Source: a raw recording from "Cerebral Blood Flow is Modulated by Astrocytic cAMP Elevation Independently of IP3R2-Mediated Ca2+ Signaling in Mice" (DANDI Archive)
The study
The authors ask whether a rise in astrocyte cAMP changes the diameter of brain blood vessels, and whether this needs calcium release through the IP3 receptor type 2 (IP3R2). bPAC, a bacterial enzyme that makes cAMP under blue light, is expressed in mouse cortical astrocytes by AAV.

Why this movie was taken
It is one of many recordings comparing IP3R2 knockout and control mice. An awake male knockout, about 15 weeks old, with bPAC in astrocytes is filmed from above over somatosensory cortex with a one-photon macroscope. Albumin-mScarlet labels plasma, so surface vessels are bright; cAMP and calcium are not shown. Left: fluorescence. Right: smoothed brightness change from the first 14 s (grey none, white brighter, black dimmer; -5% to +5%). Bright lines along both walls mean widening, dark lines narrowing; one bright and one dark wall means movement. Blue light is on from 14.2 to 15.2 s; its leak can dim all vessels then. The 89.4 s clip is an excerpt with 3 raw frames averaged (about 0.6 s per frame). Small sideways shifts were corrected and broad brightness changes divided out. Slow, even brightening can come from background bleaching. Scale unknown.

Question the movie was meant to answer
Does vessel diameter change after the light pulse in a mouse lacking IP3R2, and if so in which vessels, in which direction and when?

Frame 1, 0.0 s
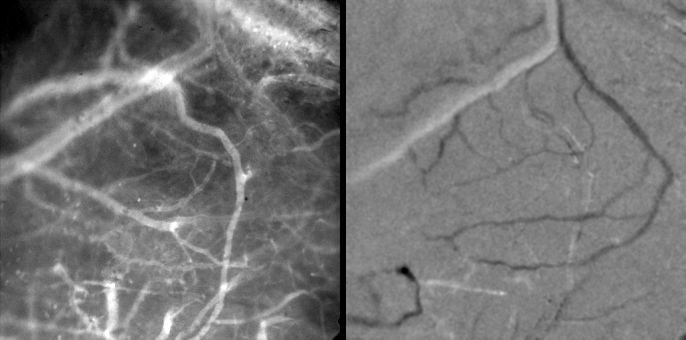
The system is the blood supply of awake somatosensory cortex: pial arteries feed penetrating arterioles and capillaries, and veins drain the tissue. Arterial smooth muscle sets most of the resistance, and its tone shifts with arousal, movement and neuronal activity. Astrocyte endfeet wrap vessels within the tissue and can release vasoactive signals; surface arteries are thought to escape their direct influence (PMC9780254), so a response seen here might have to spread up from penetrating arterioles. The blue pulse should make bPAC raise cAMP; because IP3R2, the astrocytes' main route for releasing stored calcium, is missing, any response would have to use another path.

No pulse has arrived. The winding vessel in mid-field, which seems to cross the broad trunk and continue beyond it, is probably an artery, and its width sits at its pre-pulse mean. The long branching tree, faint in plasma fluorescence, joins the trunk and is probably a venous tributary. It is darker than its mean across its full width down to fine side branches, while the trunk is brighter across its width. Opposite full-width changes without paired wall lines fit differing plasma and red-cell content better than calibre. Any later response must exceed this spontaneous fluctuation.

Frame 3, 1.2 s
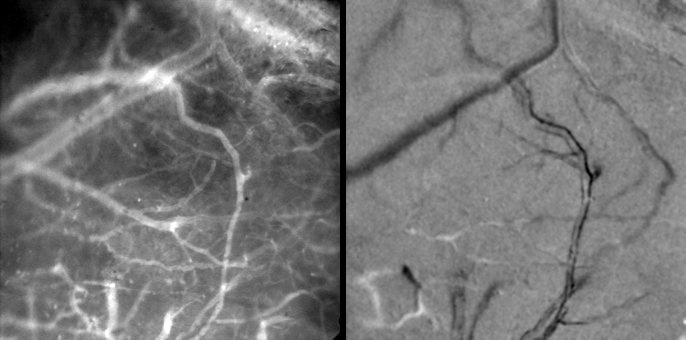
Before any light, the winding artery constricts by itself. Dark lines run along both of its walls over its whole length, and its half-maximum width falls about 7% below the pre-pulse mean at 0.6 s and 12% below by 1.2 s (16% in the lower half). The branch upstream of the trunk and several vessels near the lower edge dim at the same time, as expected if smooth muscle tightens across one arterial network, perhaps with arousal or movement in this awake mouse.

The probable veins change differently. The broad trunk swings from brighter to clearly dimmer than average across its width, already past neutral at 0.6 s, which fits shifting plasma and red-cell content better than a wall response. The faint tree loses most of its dimming, and some distal twigs become brighter than average, so plasma-richer blood is probably entering the fine branches first. A small distal loop flips from dark to bright, probably as its plasma stream changes. None of this can be bPAC-driven.

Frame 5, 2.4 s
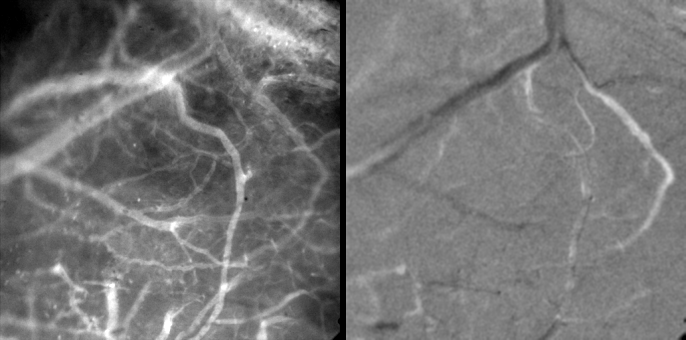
Plasma-rich blood passes down the faint venous tree toward the trunk. Its fine distal branches brighten first, at 1.8 s, while the upper stem is still dark. By 2.4 s most of the stem is bright across its full width, the distal branches have faded, and only the short stretch joining the broad trunk stays dark. A change that travels toward the trunk suggests venous drainage with varying red-cell content. The V-shaped branches that drain separately into the trunk brighten at 1.8 s too, so the plasma-rich blood probably arrived in several territories together rather than from one capillary bed.

The broad trunk remains dimmer than average but is recovering, most clearly at the end farthest from this junction.

The winding artery relaxes: still about 10% narrower than its pre-pulse mean at 1.8 s, it is back at that mean by 2.4 s. So quick a return is at the fast end for smooth muscle, and relief-like tissue texture at 1.8 s suggests brief movement contributes. All of this precedes the light.

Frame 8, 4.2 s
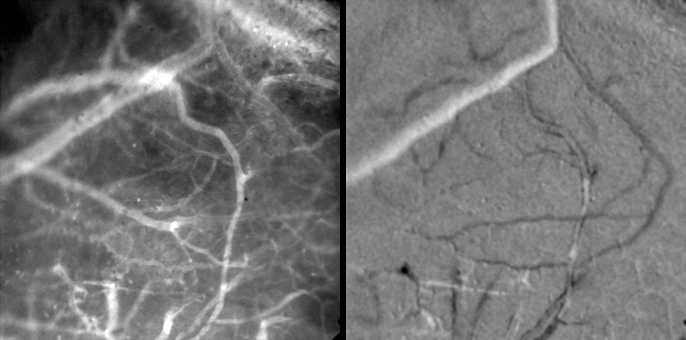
The plasma-rich pulse moves on from branches into the main vein. It reaches the junction of the faint tree with the broad trunk by 3.0 s while fading farther upstream, and by 4.2 s the whole tree is darker than average. The trunk brightens first at its far end by 3.0 s, then along its full length and past the junction by 3.6–4.2 s. Its small side branches brighten at 3.0 s and are dark by 4.2 s, while the trunk peaks. That order, branch then trunk about a second later, fits plasma-rich blood being collected and followed by blood richer in red cells; simultaneous dilation fits less well. Because branches of separate territories brighten together, the variation may arise upstream or systemically rather than in uneven local capillaries.

The winding artery is slightly wide at 3.0 s, about 3% above its pre-pulse mean, then narrows to about 7% below it by 4.2 s with dark lines along its upper walls. Its upstream branch dims too, so brief constriction is likely, although relief-like tissue texture shows that movement contributes. Blue light is still ten seconds away.

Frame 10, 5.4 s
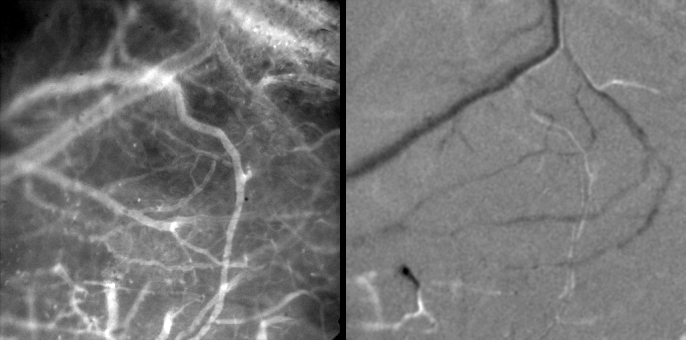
The probable veins are carrying blood from different tributaries as separate streams that have not yet mixed. At 4.8 s the trunk's plasma-rich blood is giving way to dimmer blood: a dark side branch enters and continues as a dark strip along its own side of the trunk toward the bend, while a paler strip persists opposite. Beyond the bend, the faint tree's dark blood likewise keeps to the wall on its side. By 5.4 s the trunk is dark across most of its width, and a newly bright tributary of the faint tree appears to feed a thin bright line along one edge. Such layered laminar inflow strongly supports venous drainage with varying red-cell content, not narrowing.

The winding vessel lacks these full-width swings and changes at its walls instead, as an artery should. Its upper dark lines fade and thin bright lines appear by 5.4 s, as its width goes from about 3% below to 3% above its pre-pulse mean. Its smooth muscle is probably relaxing slightly, still before any blue light.

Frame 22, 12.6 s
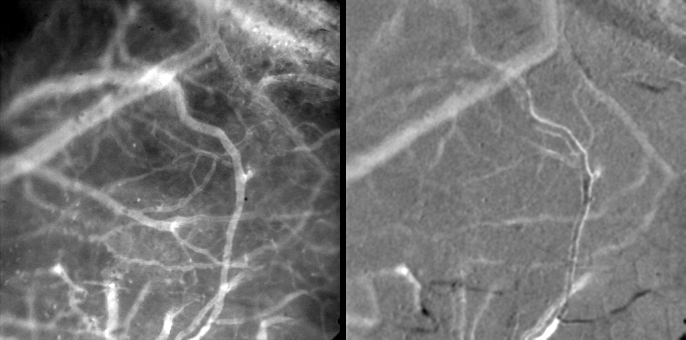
The winding artery oscillates and then dilates clearly, still before any blue light. Its width rises and falls by a few percent about every three seconds, peaking near 6.0 and 9.6 s. It shows short dark wall lines at 11.4 s, then by 12.6 s strong bright lines along both walls, with the upper half about 10% and the lower half about 14% wider than the pre-pulse mean. Its continuation across the trunk brightens too. Probably the mouse moved or became aroused, relaxing arterial muscle; relief-like texture lower down shows that some movement accompanies it. bPAC cannot be the cause, so dilation of this size is part of the vessel's spontaneous range.

The probable veins keep draining blood of changing content. The broad trunk is bright by 6.6 s, dark by 9.0 s and bright again by 12.6 s, too often for slow wall tone. Fine tributaries brighten at 9.0 s and the faint tree's main stem at 10.2 s, when a bright strip hugs the trunk's tributary side; this again fits laminar venous inflow.

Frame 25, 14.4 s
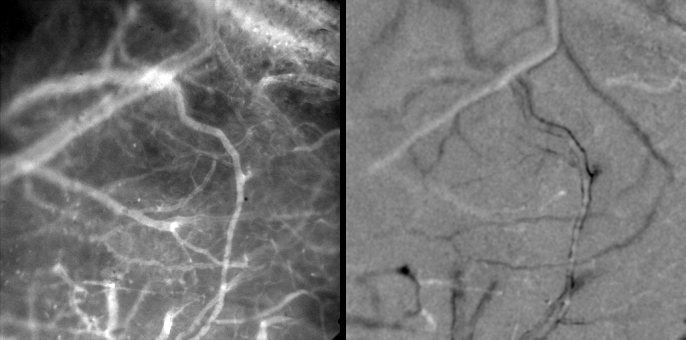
The winding artery swings from wider to narrower, but this begins too early to be a bPAC effect. Strong bright lines along both walls persist at 13.2 s, when it is about 8% wider than its pre-pulse mean, fade at 13.8 s and are replaced at 14.4 s by dark lines along both walls, at about 6% narrower. The wall lines were already reversing before the blue light, and cAMP would have had only a fraction of a second to build. Arterial muscle regaining tone is the likelier reading, because the upstream branch and several blurred vessels near the lower edge darken in step. The small vessel there that swaps its bright and dark ends is more probably passing a stretch of plasma.

The probable veins again carry changing blood. The faint tree is plasma-bright at 13.2 s, darkens in its lower segment at 13.8 s, then along its whole stem by 14.4 s. Several other tributaries also darken before the light, while the trunk stays brighter than average, so light leak cannot explain most of this dimming, though it may add to the last frame.

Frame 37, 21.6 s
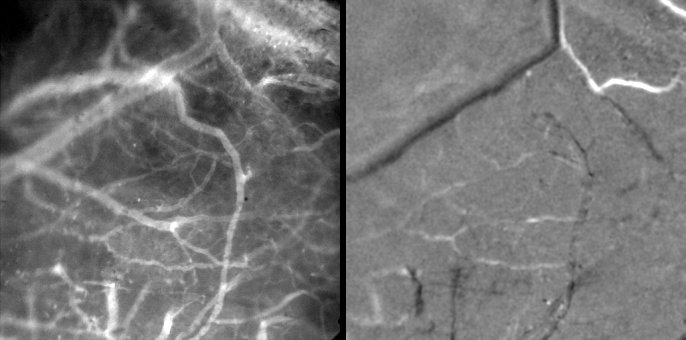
The winding artery shows no dilation in the first seven seconds after the blue pulse; it oscillates on the narrow side. Dark lines along both walls deepen at 15.6 s, when its width is about 17% below the pre-pulse mean (23% in the lower half), nearly fade by 18.0 s, return strongly at 19.2–20.4 s at about 15% below, and are faint again by 21.6 s, near the mean. A slow cAMP-driven relaxation should build steadily toward bright walls, and none does. The earlier dilation raises the baseline by only about 1%, so it cannot explain this narrowing. The upstream branch and several vessels near the lower edge darken in step, so smooth muscle is probably contracting across the arterial network about every four seconds, with brief movement adding at times. Fast vasomotion, a startle to the light or a light effect could each contribute.

The probable veins continue their plasma swings. Fine tributaries brighten at 18.6 s, the faint tree's stem at 19.2 s and the trunk about half a second later. The trunk is dark again at 21.6 s, when a plasma-rich side branch feeds the faint tree's stem, whose upstream part is dark, and continues as a thin stream along one wall of the trunk beyond the bend. This again supports laminar venous drainage, not a bPAC response.

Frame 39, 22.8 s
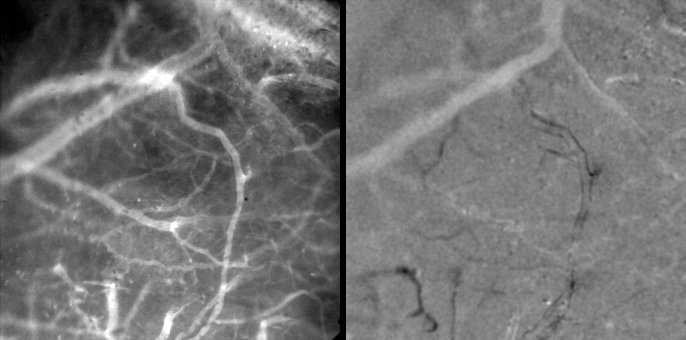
The winding artery shows no dilation 8 s after the pulse, and its upper half is again narrower than the pre-pulse average. Its dark wall lines thin out at 22.2 s, then return along both walls at 22.8 s and extend onto a small side branch. The lack of relief-like texture in the surrounding tissue makes a brief rise in arterial tone more plausible than movement. So quick an oscillation does not look like a building cAMP response.

The probable veins continue their plasma swings. At 22.2 s the faint tree brightens from its lower branches to the junction. Beyond the bend, plasma-rich streams follow opposite walls, one from this tree and one probably from a tributary on the trunk's other side. By 22.8 s the trunk is bright across its width. Dark blood in a fine tributary, first visible away from the trunk, now reaches it, again supporting venous inflow over dilation.

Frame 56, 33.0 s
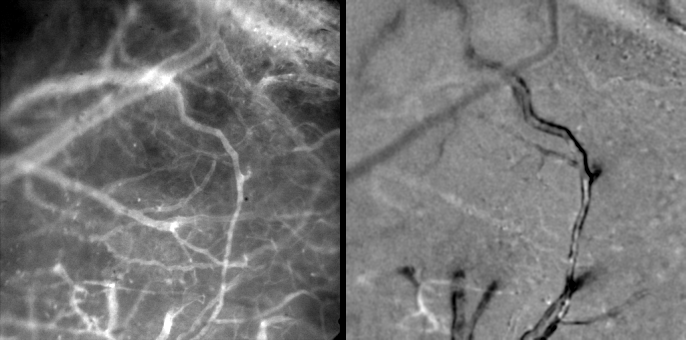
The winding artery constricts repeatedly, then dilates briefly about 16 s after the pulse before its strongest constriction so far. Dark lines along both walls mark widths about 12% below the pre-pulse mean at 23.4–24.6 s, ease at 25.8–26.4 s, deepen to about 14% below at 27.6 s and fade by 29.4 s. At 30.0–31.2 s they give way to bright walls and a plasma-bright lumen. At 30.6 s the upper half is about 6% and the lower half 10% wider than that mean, and the upstream branch brightens too. By 33.0 s the artery is about 19% narrower, with side branches, the upstream branch and several vessels near the lower edge narrowing with it. The dilation lasts under two seconds, no larger than the one before the light, so it fits spontaneous relaxation within an oscillation of about four seconds better than cAMP building up. A light-evoked constriction cannot be excluded, but the full relapse argues against one steady response.

The probable veins show the clearest pulse yet: fine tributaries of several territories brighten together at 25.8 s, the faint tree carries it to the junction at 26.4 s, sending a stream along the trunk's wall, and is dark by 27.6 s.

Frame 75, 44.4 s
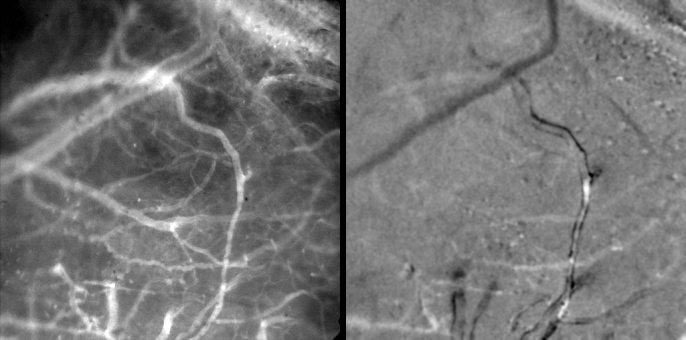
The winding artery relaxes from its strong constriction, then tightens again, without passing its pre-pulse calibre in this interval. Its width recovers from about 19% below the pre-pulse mean at 33.6 s to 9% below at 36.6 s, dips at 37.8 s and comes within about 3% of the mean at 40.8 s, when the upper wall lines nearly vanish. Dark lines return along both walls by 42.6 s, reach almost the earlier strength at 43.2 s, at about 17% below, and persist at 44.4 s. Constrictions about five seconds apart, superimposed on a narrower mean, fit fast vasomotion; awake-mouse work follows vasomotion between 0.05 and 0.25 Hz (PMC12361817). One wall is consistently darker, so slight displacement or one-sided tethering probably shapes the lines, but the width itself falls.

The lower half narrows in step. A segment just below a side branch nevertheless stays bright even at 40.8 s, so steady brightening there is not simply passing plasma; a small change in depth or focus is possible.

Plasma swings continue in the probable veins. A thin tributary flashes bright at 34.8 s and is gone by 36.6 s, too quickly for dilation, and the trunk is bright at 42.6 s but dark at 44.4 s.

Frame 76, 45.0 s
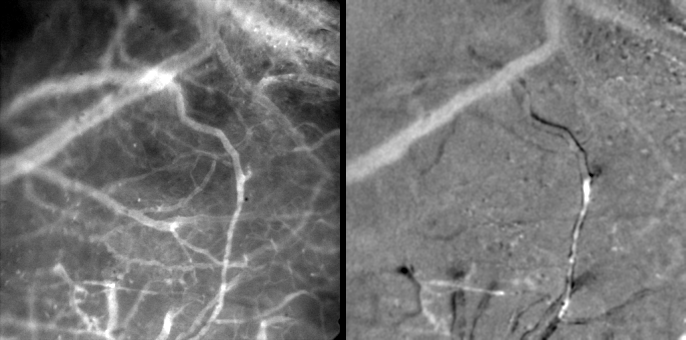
The trunk, probably a vein, has refilled with plasma-rich blood within one frame: it goes from darker to brighter than average along its whole visible length, past the bend. The change is even from wall to wall, without the paired edge lines that widening should produce, and 0.6 s is very fast for a wall to relax. Several thin tributaries lower in the field that were plasma-bright at 44.4 s fade, and two fine side branches turn dark, as the trunk brightens. That is the branch-then-trunk order expected when one plasma-rich pulse drains from tributaries into the collecting vein, rather than a shared dilation.

The winding artery barely changes. About 30 s after the light it is still about 11% narrower than its pre-pulse mean, with dark lines along its upper half, stronger on one wall, so its smooth muscle is probably holding tone. The bright segment below the side branch persists too, which further weakens passing plasma as its cause. No artery shows a new light-linked dilation.

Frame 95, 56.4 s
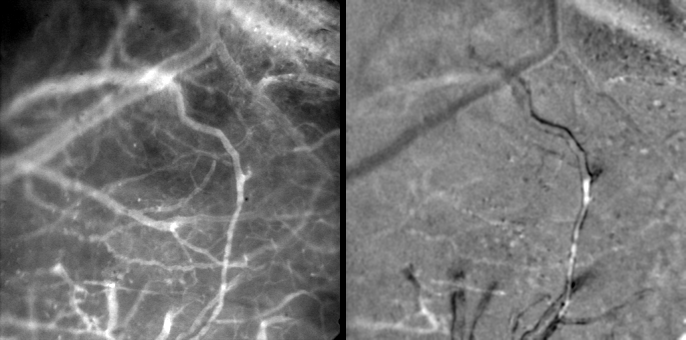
The winding artery now holds its constriction instead of cycling out of it. From 45.6 to 56.4 s its upper half stays about 10–14% narrower than the pre-pulse mean and its lower half roughly 11–21% narrower, with only small fluctuations. Dark lines extend into the upstream branch beyond the trunk, and the dark vessels near the lower edge behave like further branches of the same network. Venous widths barely change, so refocusing is unlikely to explain it: muscle tone has probably stayed raised, about 40 s after the light. The cause is open. Arousal-linked tone or a late light-evoked constriction are possible. The bright core below the side branch, which brightens while the vessel narrows, could still reflect a small change in depth. No dilation follows in this artery.

The venous plasma pulses quieten over the same interval, as if both rhythms shared a source such as arousal or breathing. The trunk darkens slightly by 46.8 s, brightens briefly near 48.0 s, then carries a plasma-rich stream along its tributary side at 50.4 and 54.6 s beside darker blood, before darkening across its width at 56.4 s. These unmixed streams again indicate changing inflow, not changing calibre. The broad vessel alongside stays mildly bright without paired wall lines, so widening there is unproven.

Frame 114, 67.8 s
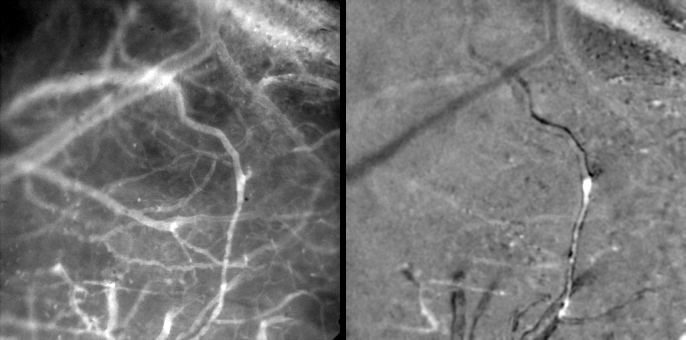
The winding artery stays narrower than its pre-pulse average for another 11 s, so more than 50 s after the light it still has not dilated. Its tone begins to fluctuate more again: it eases most at 60.6–61.2 s, to about 6% below the pre-pulse mean, tightens to about 15% below at 63.0 s, eases at 64.2–65.4 s and tightens again by 66.6 s. The lower half and the upstream branch follow, so smooth muscle is probably holding a raised tone with vasomotion on top. The lasting bright segment below the side branch is the part that width changes do not explain, and a small change in depth there is possible.

Venous pulses return, once every three seconds or so. Fine tributaries, including the V-shaped pair, brighten together at 57.0, 60.0 and 64.8 s while the trunk is still dark, and the trunk turns plasma-bright about 0.6–1.2 s later, at 57.6, 60.6 and 66.0 s; it is dark again at 67.8 s. The opposite brightness of branches and trunk is therefore mainly a transit delay along the drainage path, rather than separate territories or shared calibre change.

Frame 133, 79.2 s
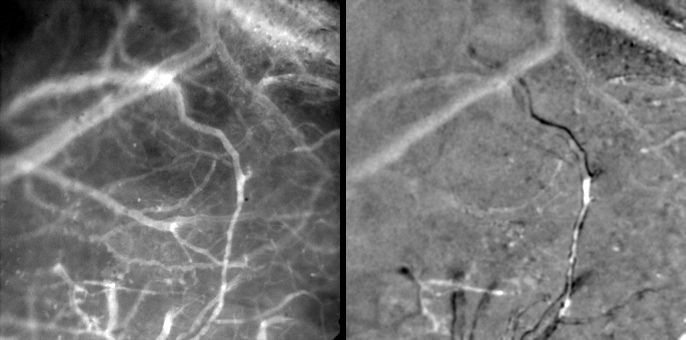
The winding artery eases its constriction and then tightens again, still without dilating about 64 s after the light. The dark lines along both walls are strong at 69.6 s, thin at 71.4–73.2 s, when its width is about 9–11% below the pre-pulse mean, deepen to about 16% below at 75.6 s, ease near 78.0 s and are marked again at 79.2 s. The upstream branch beyond the trunk weakens and darkens in step, which fits smooth muscle contracting across one arterial network, probably with vasomotion superimposed on raised tone. The lower half looks brighter at 71.4–73.2 s, but its half-maximum width also stays below the mean, so its core brightens without widening. A late light-evoked constriction remains possible.

The probable venous trunk turns bright at 69.6 s, dark at 71.4 s and bright across its width at 79.2 s. At 75.6 s a plasma-rich stream follows its tributary side beside darker blood, again fitting unmixed inflow. A V-shaped pair of fine branches flashes bright at 68.4 and 78.6 s, together with the faint tree's tributaries and just before the trunk, and is otherwise dark; passing plasma fits better than lasting narrowing.

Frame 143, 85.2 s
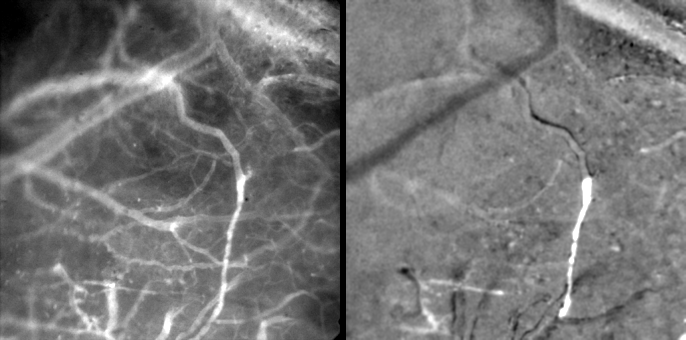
The winding artery eases its constriction in two short steps about 70 s after the light, without passing its pre-pulse calibre. Its dark wall lines are strong to 81.0 s, thin at 82.2 s, return at 83.4 s and thin again by 85.2 s, with the upper half going from about 15% to 10% below its pre-pulse mean each time. The upstream branch beyond the trunk fades similarly, as expected of linked smooth-muscle tone.

The lower half turns bright almost across its width by 85.2 s, having also brightened at 82.2 s as the upper walls eased. This is not dilation beyond the earlier calibre: its core is about a quarter brighter than before the light, but its half-maximum width is still about 17% below the pre-pulse mean. More plasma, or a small local change in depth or focus, would explain it better. So late and local a change is not evidence for bPAC-driven dilation.

Fine tributaries of the faint tree brighten at 82.8 s and its stem at 83.4 s; by 84.0 s the probable venous trunk carries a plasma-rich stream along that tributary side, then darkens across its width by 85.2 s, again fitting changing inflow.

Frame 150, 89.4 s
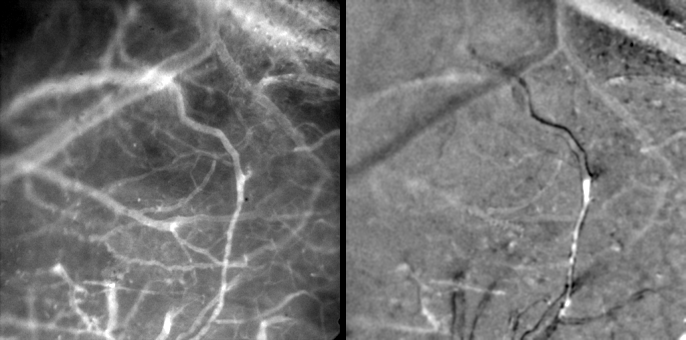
The winding artery tightens again as the clip ends, about 74 s after the pulse. The dark lines along both walls of its upper half are thin at 85.8 s, with the width about 6% below its pre-pulse mean, strongest at 87.0–87.6 s at about 14% below, thin at 88.2–88.8 s and marked again at 89.4 s at about 12% below, so smooth-muscle tone probably fluctuates around a raised level. The lower half follows the same cycle and loses its full-width brightness from 86.4 s, leaving a thinner, broken bright core with dark edges. That brightening was therefore brief, not a growing dilation.

The faint tree is plasma-bright at 86.4 s and fades by 87.6 s. The probable venous trunk goes from very dark at 85.8 s to near neutral at 87.6 s, then dark again, as expected of changing red-cell content.

Without IP3R2, this recording shows no sustained light-locked dilation. The artery instead ends about a tenth narrower than before the light. The pre-pulse dilation raised the baseline too little to account for this, but the narrowing cannot be attributed to bPAC without a no-light or IP3R2-intact comparison.

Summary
Pial arteries feed this awake cortex and set resistance through smooth-muscle tone, while veins collect blood from many capillary territories. The winding mid-field vessel behaves like an artery. Before the light its width already rose and fell about every three seconds, from about 12% below its pre-pulse mean at 1.2 s to 10% above it at 12.6 s. That dilation was reversing at 13.8 s, before the 14.2 s pulse. Afterwards the artery constricted at 15.6, 19.8, 24 and 27.6 s, dilated briefly at 30.0–31.2 s (about 6% above the mean, 10% in the lower half), constricted to about 19% below it at 33.0–33.6 s, came within about 3% of it at 40.8 s, then stayed about 12% narrower on average to 89.4 s. The upstream branch and several vessels near the lower edge changed in step, as expected of linked arterial tone. The lower half narrowed too, although its core brightened.

The broad trunk and faint tree are probably veins. They swung between bright and dark across their whole width from 0 s to the end, probably because plasma and red-cell content varied: tributaries brightened first, the stem about 0.6 s later and the trunk about a second after that.

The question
The movie answers only partly. I saw no sustained dilation time-locked to the light in any vessel. The one dilation above pre-pulse calibre, at 30.0–31.2 s, lasted under two seconds and was no larger than that at 12.6 s. The artery's mean width instead shifted to the narrow side, by about 9% at 15–29 s and 12% at 45–89 s. The shift began just before the light, but its persistence means a light, startle or arousal effect cannot be excluded. The pre-pulse dilation inflates the baseline by only about 1%, and venous widths stayed nearly steady, so neither baseline nor refocusing explains it. The brightening of the lower half at 85.2 s came without widening. In one wild-type recording from another mouse, arteries widened by up to about 20% near 34–36 s, but also by about 15% before the pulse, and blue light alone can dilate arterioles in naive anaesthetised mice (PMC5290324). cAMP was not measured. So one recording cannot show that bPAC caused narrowing, or that losing IP3R2 prevented dilation.

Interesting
Blood from different tributaries appears to run unmixed in the veins. At 5.4 s a bright branch feeds a thin bright line along one trunk edge beside dark blood. Fine branches of separate territories nevertheless brighten together (25.8, 57.0, 60.0 s), so part of the variation probably arises upstream or systemically. I am fairly confident of the order; labelled red cells and line-scan imaging with breathing records would test the cause.

Arterial tone oscillates every three to five seconds, then holds steadier at 45.6–56.4 s, when the venous pulses also quieten. This could be vasomotion and arousal acting on both. I am moderately confident of the fluctuation, not its cause. Pupil and movement tracking, no-light trials and bPAC-free controls would separate these.

The artery's brightness changes abruptly just below a side branch: dark walls above, a bright core below (56.4, 89.4 s), while both halves narrow. A small change in depth or plasma distribution seems likely; my confidence is low. Two-photon cross-sections on both sides of the branch would measure true calibre.

